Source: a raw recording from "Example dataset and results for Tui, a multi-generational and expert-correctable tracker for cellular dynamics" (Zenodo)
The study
The authors provide synthetic and live-cell movies, with masks and lineage annotations, to demonstrate and benchmark Tui, software that follows cells and their lineages through time and lets an expert correct the tracks.

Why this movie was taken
It is the archive's experimental electrotaxis example. Live adherent T98G human glioblastoma cells are exposed to a direct-current electric field, probably in a microfluidic channel. Label-free phase contrast (grey), one field of view, 1024 x 1022 pixels, about 0.87 µm per pixel; 37 frames, one every 10 min, 0 to 6 h by published timing (no printed clock). The field is inferred to be on throughout, but its onset is not recorded. Its strength is uncertain (3 V/m in the dataset's paper; 300 V/m is likely from the earlier study cited). Its direction in the image, and so the anode and cathode sides, is not recorded. Surface coating is unknown; no drug is mentioned. There is no field-free control. The bright curved band at left and the diagonal line at upper right appear to be chamber features. Frames are unregistered 8-bit exports, apparently scaled one by one, with contrast rising slowly, so brightness is not quantitative.

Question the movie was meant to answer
How do the shape, position and number of individual cells change, if at all, over 6 h in the field, and can each cell and any descendants be followed?

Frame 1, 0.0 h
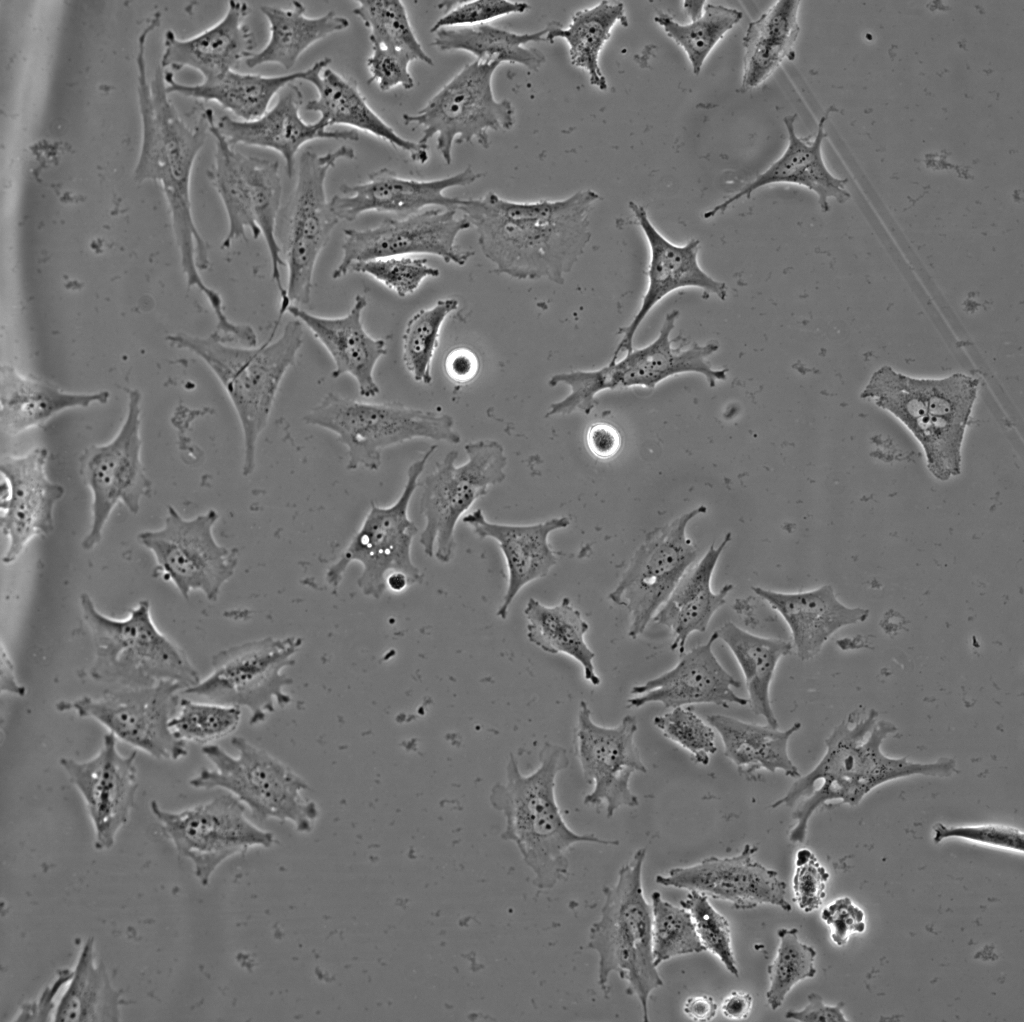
T98G glioblastoma cells crawl by extending actin-driven lamellae, gripping the substrate through integrin adhesions, and pulling up the rear with actomyosin. In other electrotaxis work, a direct-current field is thought to bias this machinery by redistributing charged membrane proteins and altering ion fluxes and PI3K signalling, so that protrusion favours one side; which side depends on cell type and coating. This movie asks whether these cells turn, elongate, travel or divide over 6 h in the field. Field onset is unrecorded, so this frame may not be an unstimulated baseline.

Most cells are now firmly adherent and individually polarized, but share no obvious axis: spindles with long tails lie among multipolar stellate cells and broad, thin lamellae, as expected of a mesenchymal line. Nuclei with dark nucleoli show in the flatter cells. Cells touch and overlap in loose groups without forming a sheet, leaving open substrate to move into.

Two compact, strongly refractile round cells near the centre have lost their spread shape. They could be in mitosis, when adhesions are dismantled, or be detaching or dying; no chromosome plate is clear enough to decide. The small, knobbly cells near the lower right look more like stressed, blebbing cells. Later division or respreading would separate these possibilities.

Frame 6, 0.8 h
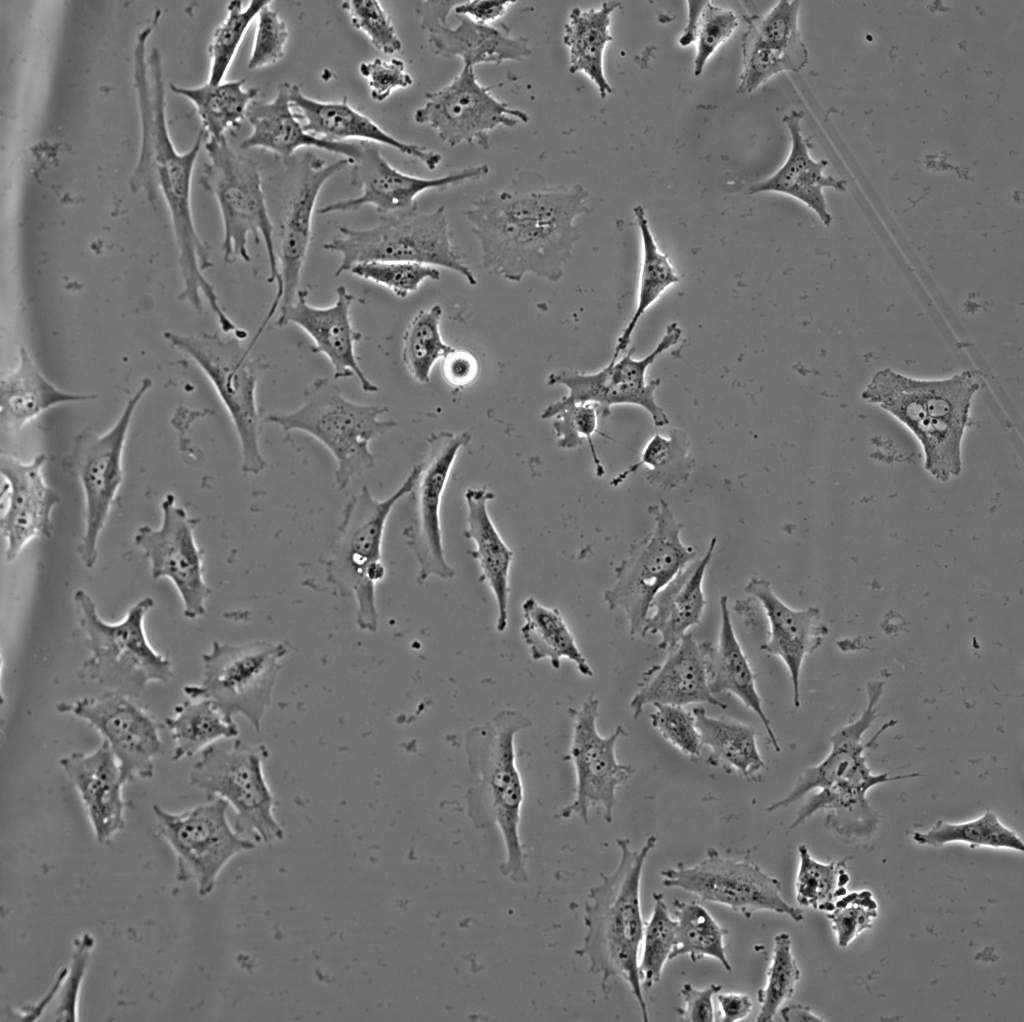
One of the two round central cells was in mitosis. It lengthened, cleaved by 0.3 h, and its daughters blebbed vigorously before flattening. A fine strand, probably the intercellular bridge, still joined them at 0.7 h. Each daughter now spreads a thin lamella away from its sister, as expected when adhesions and Rac-driven actin protrusion are rebuilt after cytokinesis. The other round cell has neither divided nor spread, so its state remains open. Because these daughters blebbed too, the knobbly lower-right cells need not be stressed, as I suggested; they remain blebby but have partly flattened.

Several stellate or broad cells have also retracted side processes and become spindles, many lying roughly parallel to the curved chamber edge. Some of these cells have shifted modestly toward that edge while nearby debris stayed put, but others barely moved or went elsewhere. Alignment perpendicular to the field is known in other electrotaxis work, but without the field direction or a control, ordinary repolarization could explain this. The large multinucleate cell at far right has scarcely changed.

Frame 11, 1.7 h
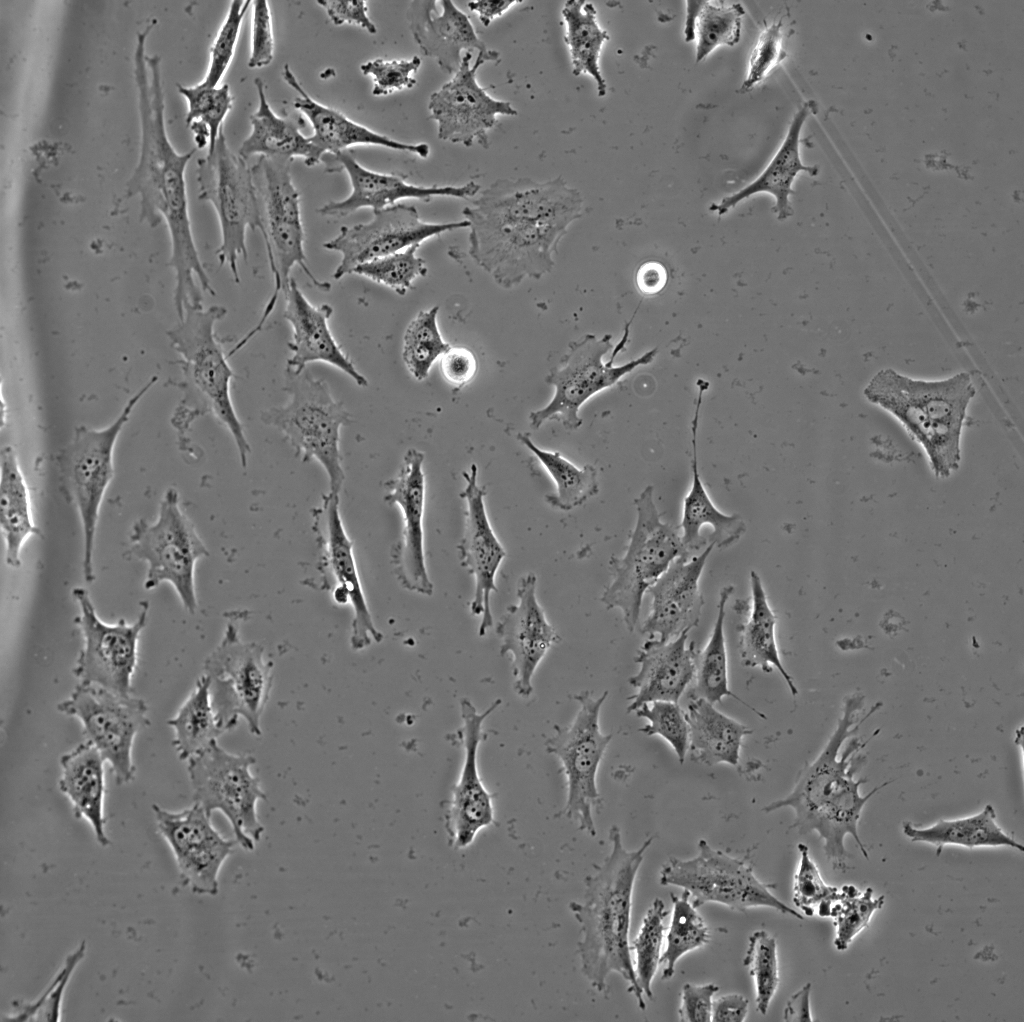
The two daughters of the earlier division have become migrating cells. Within 50 min each traded its rounded spread for a front lamella and a trailing process, and each moved roughly 50–65 µm. The right-hand daughter now drags a long, beaded tail, showing that its front advances faster than its rear adhesions release.

Meanwhile the slender cell above them rounded up between 1.0 and 1.3 h, leaving a fine retraction fibre anchored to its old tail by the stellate cell. A faint dark bar now lies roughly across the line of that fibre, probably a metaphase plate, so adhesion disassembly and cortical tension at mitotic entry are the likeliest cause. The broad cell at the top right has also contracted and become refractile. The older round cell has not changed in 1.7 h, making ordinary mitosis less likely; it may be arrested or dying.

More central cells have narrowed parallel to the chamber edge, and several shifted modestly toward it. This strengthens the case for a shared bias, but the large multinucleate cell stayed put, and the field cannot be singled out as the cause.

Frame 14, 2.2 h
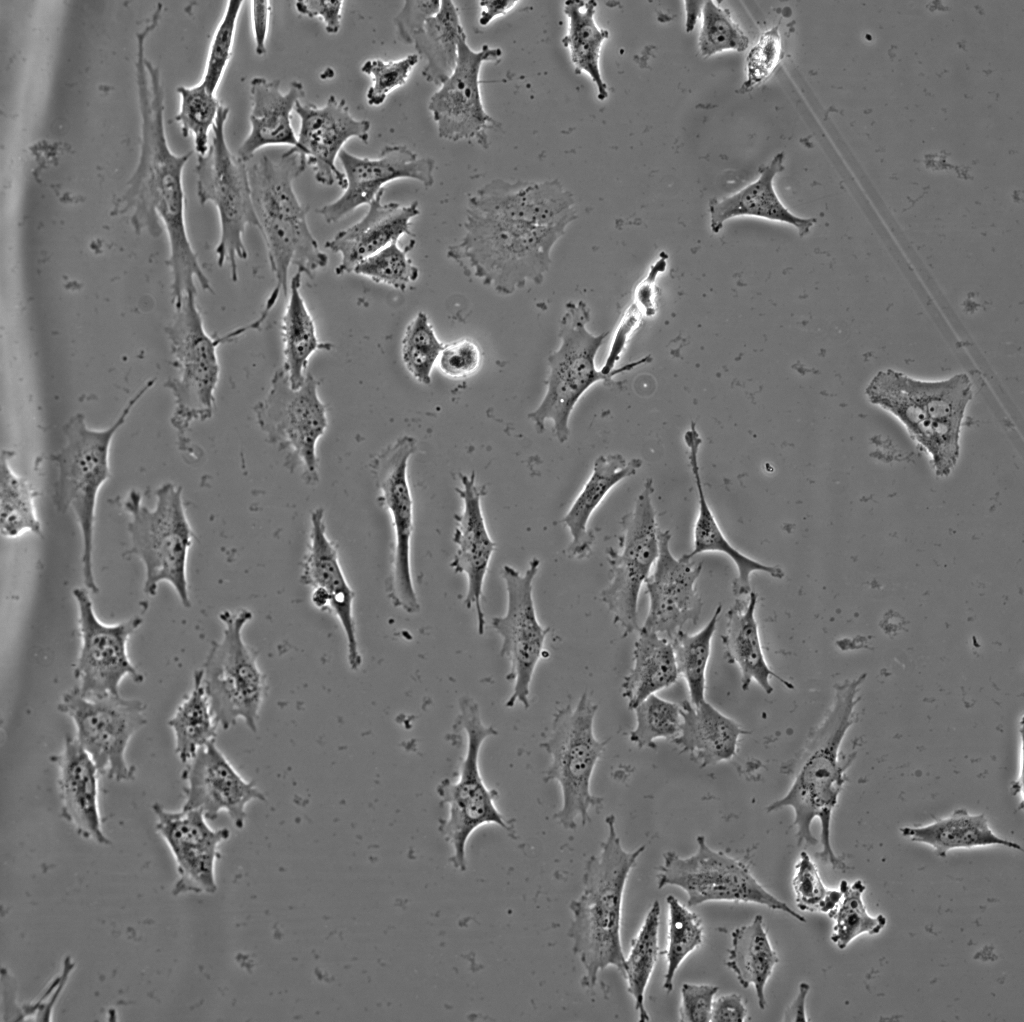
The second rounding was also mitosis. The slender cell stayed round until about 1.8 h, when it elongated slightly, and had cleaved by 2.0 h, less than an hour after rounding. Its daughters lie along its old retraction fibre and are already stretching along that line, the lower one reaching back to the stellate cell. In other cells, adhesive retraction fibres orient the spindle and guide respreading, so this axis probably reflects the mother's attachments more than the field.

The older round cell has become irregular and less bright, but whether it is respreading or dying is unclear.

The earlier left-hand daughter withdrew its tail, built a lamella on another side and turned by roughly a right angle. Its sister partly reeled in its tail while extending forward.

Near the upper chamber edge, several cells retracted long processes pointing away from it, and many central cells shifted about 5–15 µm edgeward. A turning triangular cell at upper right and the earlier left-hand daughter, moving away from the edge, show the bias is not universal.

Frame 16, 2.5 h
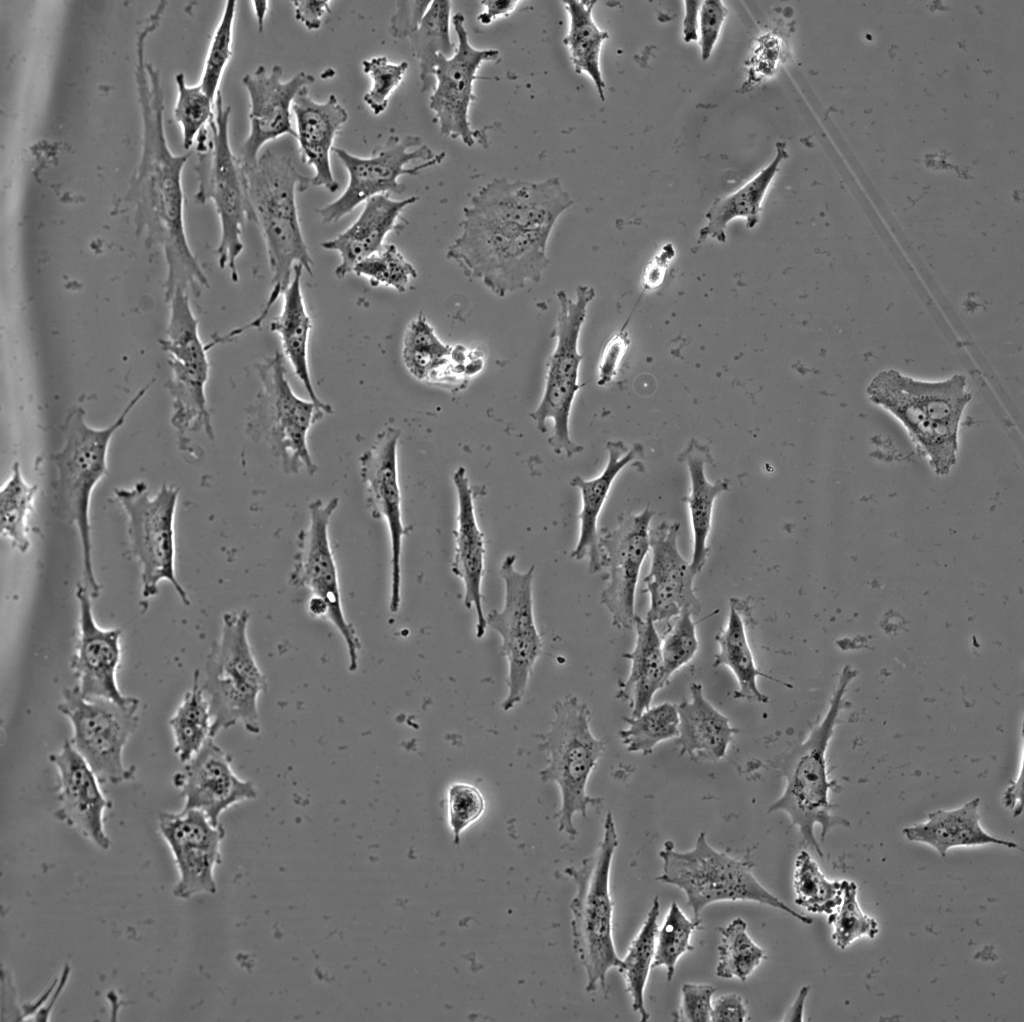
The population is now probably losing a cell as well as making them: the contracted cell at the top right has turned granular and ragged, which suggests death. The round central cell, static for so long, threw out large dark lobes by 2.3 h and is now a cluster of refractile lobes. Violent blebbing of this kind occurs in apoptosis, but also when a mitotic cell exits mitosis while its cortex is still highly contractile, as the earlier daughters showed. This cell shows no clear daughters, so its fate is open.

Meanwhile, an elongated multipolar cell in the lower centre pulled in its processes within about 10 min and is now round and refractile with a short residual tail, probably entering mitosis. The second pair of daughters has drawn apart, still joined by a fine strand, probably the intercellular bridge; the lower one no longer appears to reach the stellate cell.

That stellate cell, the upper-right triangular cell and a tripolar cell each withdrew an arm and became spindles. Two now lie roughly parallel to the chamber edge, the triangular cell obliquely. This fits selective protrusion loss, but does not identify the field as its cause.

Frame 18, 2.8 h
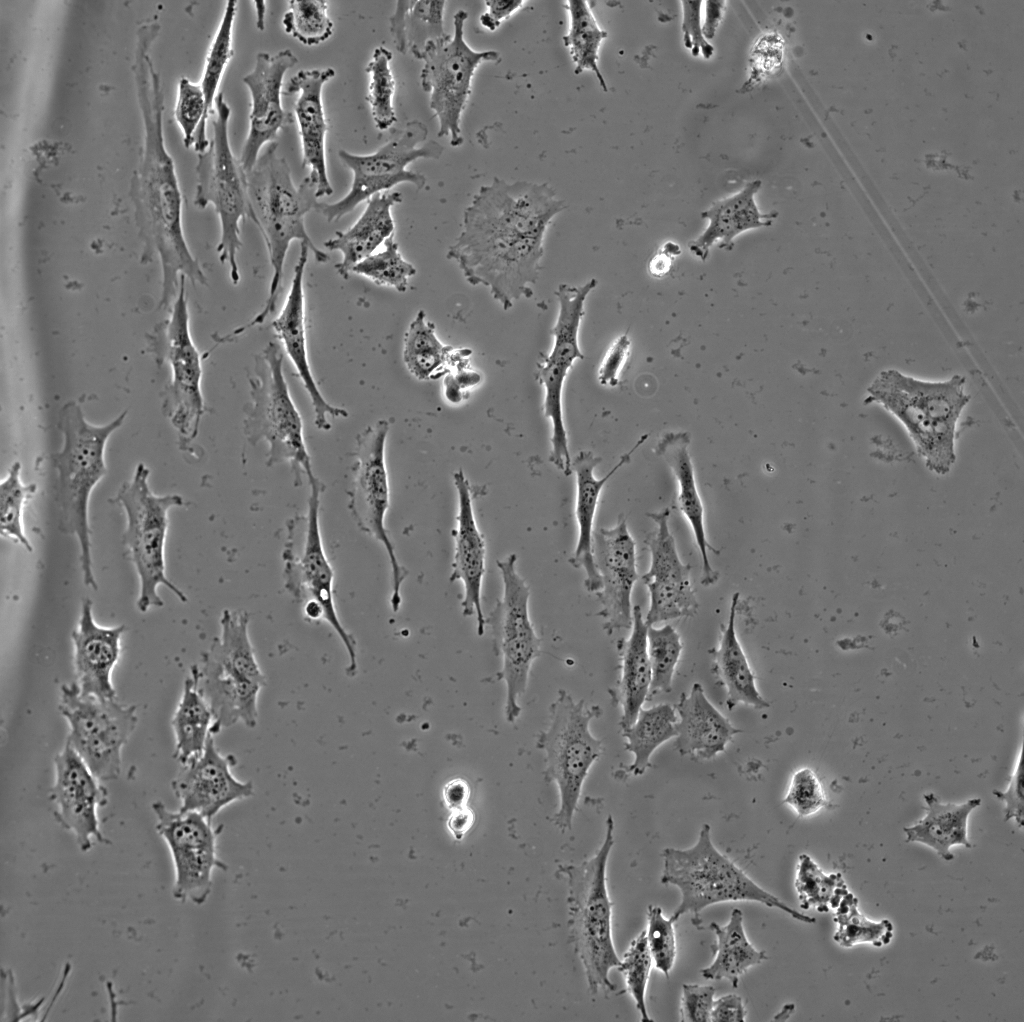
The third rounded cell was also mitotic. It lengthened slightly by 2.7 h and has now cleaved into two refractile daughters, about 20 min after it was first seen round. They lie along the line of the mother's residual tail, so remaining adhesions may again have helped set the spindle axis, although this line also runs parallel to the chamber edge. The long-tailed cell at lower right collapsed its processes within 10 min and is now compact and refractile, probably entering mitosis itself, though detachment remains possible.

The strand joining the second daughter pair, plain at 2.7 h, has thinned to a barely visible thread still rooted on the lower daughter, as expected when an intercellular bridge stretches toward abscission. The central cell remakes its large lobes from one 10-min interval to the next without cleaving. Its cortex is therefore probably still contracting, and failed division is as plausible as death.

In the central group, one cell drew in its side arms and another its fine rightward tail, leaving narrower bodies parallel to the edge. The upper-right triangular cell instead lost its spindle form and became multipolar, so the elongated state is reversible and not shared by all.

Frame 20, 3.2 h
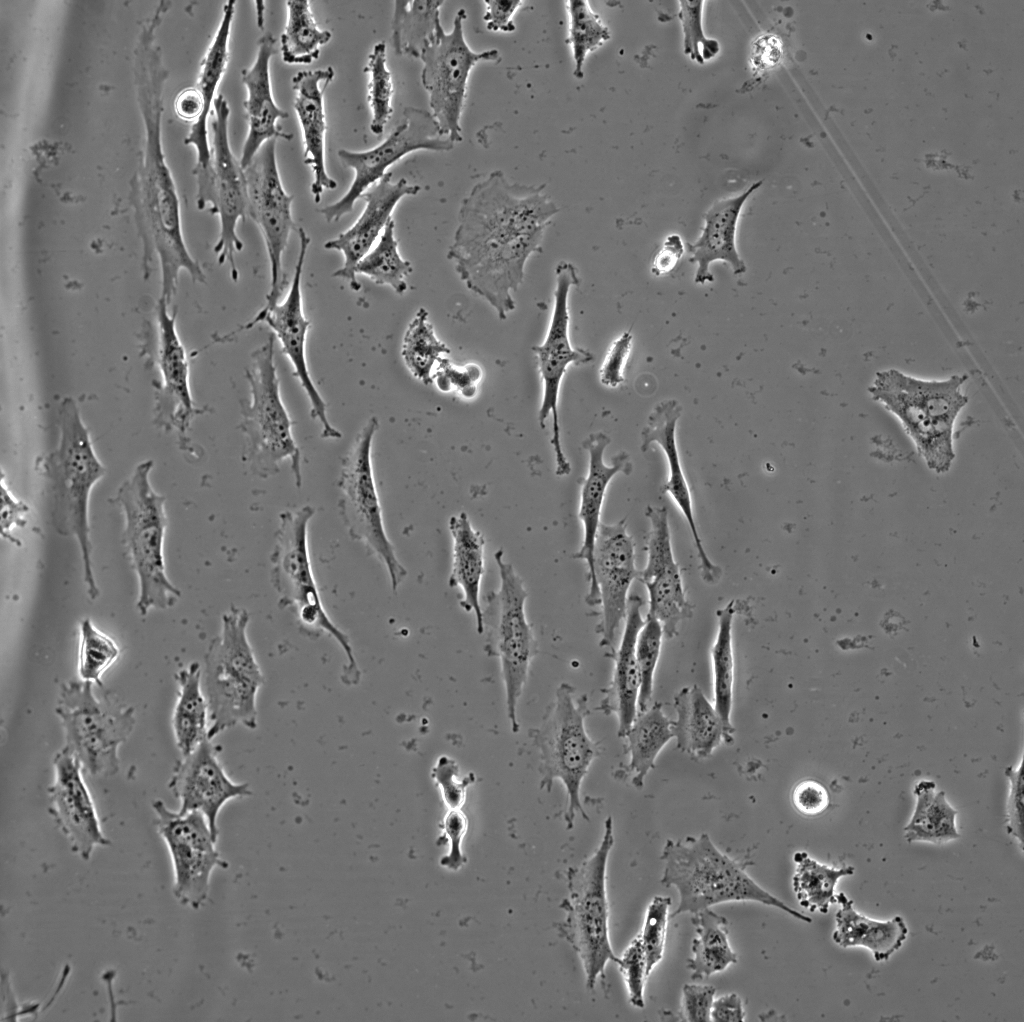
Three more cells appear to be entering mitosis. The compact lower-right cell and a small cell beside the upper-left spindles are now smooth and strongly refractile, as expected when adhesions come apart and cortical tension rises. Near the chamber edge, a third cell has contracted around dark internal bars, possibly condensed chromosomes, though no plate is certain. The latest daughters have blebbed and are extending away from each other while still joined, probably by an intercellular bridge.

In the edgeward half, several spindles carry a broad, thin lamella along the side facing the edge and a smooth, taut opposite margin, so they seem to advance sideways, across their long axis. They also pulled in processes: one lost its link to the cell above by 3.0 h, another its side arms. Such one-sided protrusion fits electrotaxis better than elongation alone, but unknown field direction and possible edge effects keep this provisional. The knobbly lower-right cells are spreading further, which weakens my stress reading.

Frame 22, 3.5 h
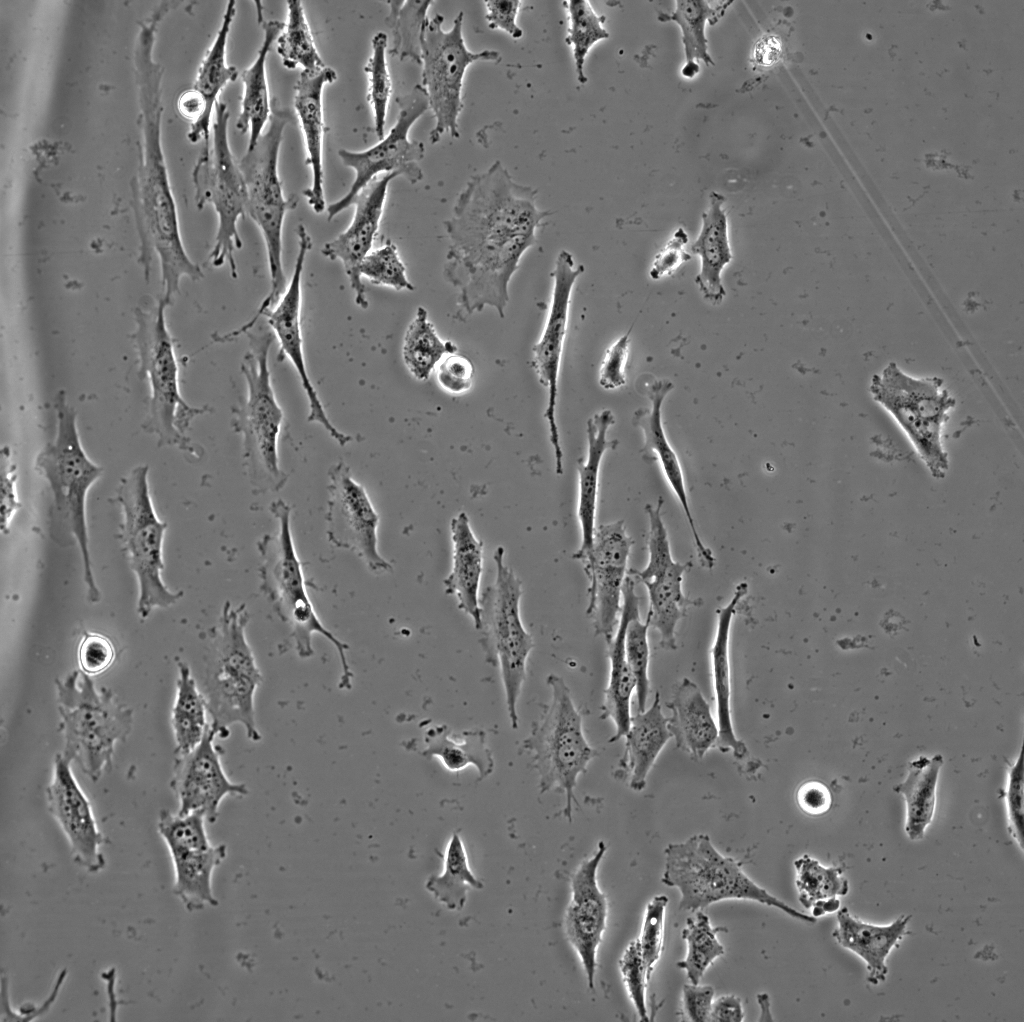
The cells are losing processes on the side facing away from the chamber edge. The upper-right multipolar cell dropped its long tail, and the cell at far right near the last dividing cell pulled in its corners; both are now spindles parallel to the edge. Even the static multinucleate cell withdrew its outer corner. One central spindle shortened by about a third while its edge-facing lamella advanced. Contraction coupled to one-sided protrusion fits electrotaxis, but edge effects remain possible; the small lower-right spindle's upper end swung the other way.

The third daughter pair stretched apart and parted by 3.5 h, with no bridge visible, probably because traction from opposing lamellae helped break or finish it. The upper daughter now spreads sideways, across the old division axis.

The edge cell has rounded fully around its dark bars, strengthening mitosis. The lower-right round cell has not cleaved some 40 min after rounding. The blebbing central cell drew its lobes back into a refractile sphere by 3.3 h and has already pushed out another large lobe. Blebbing that reverses needs a working cortex and an intact membrane, so this cell is probably alive, perhaps after a failed division. One knobbly cell has blebbed again, so its spreading was not steady.

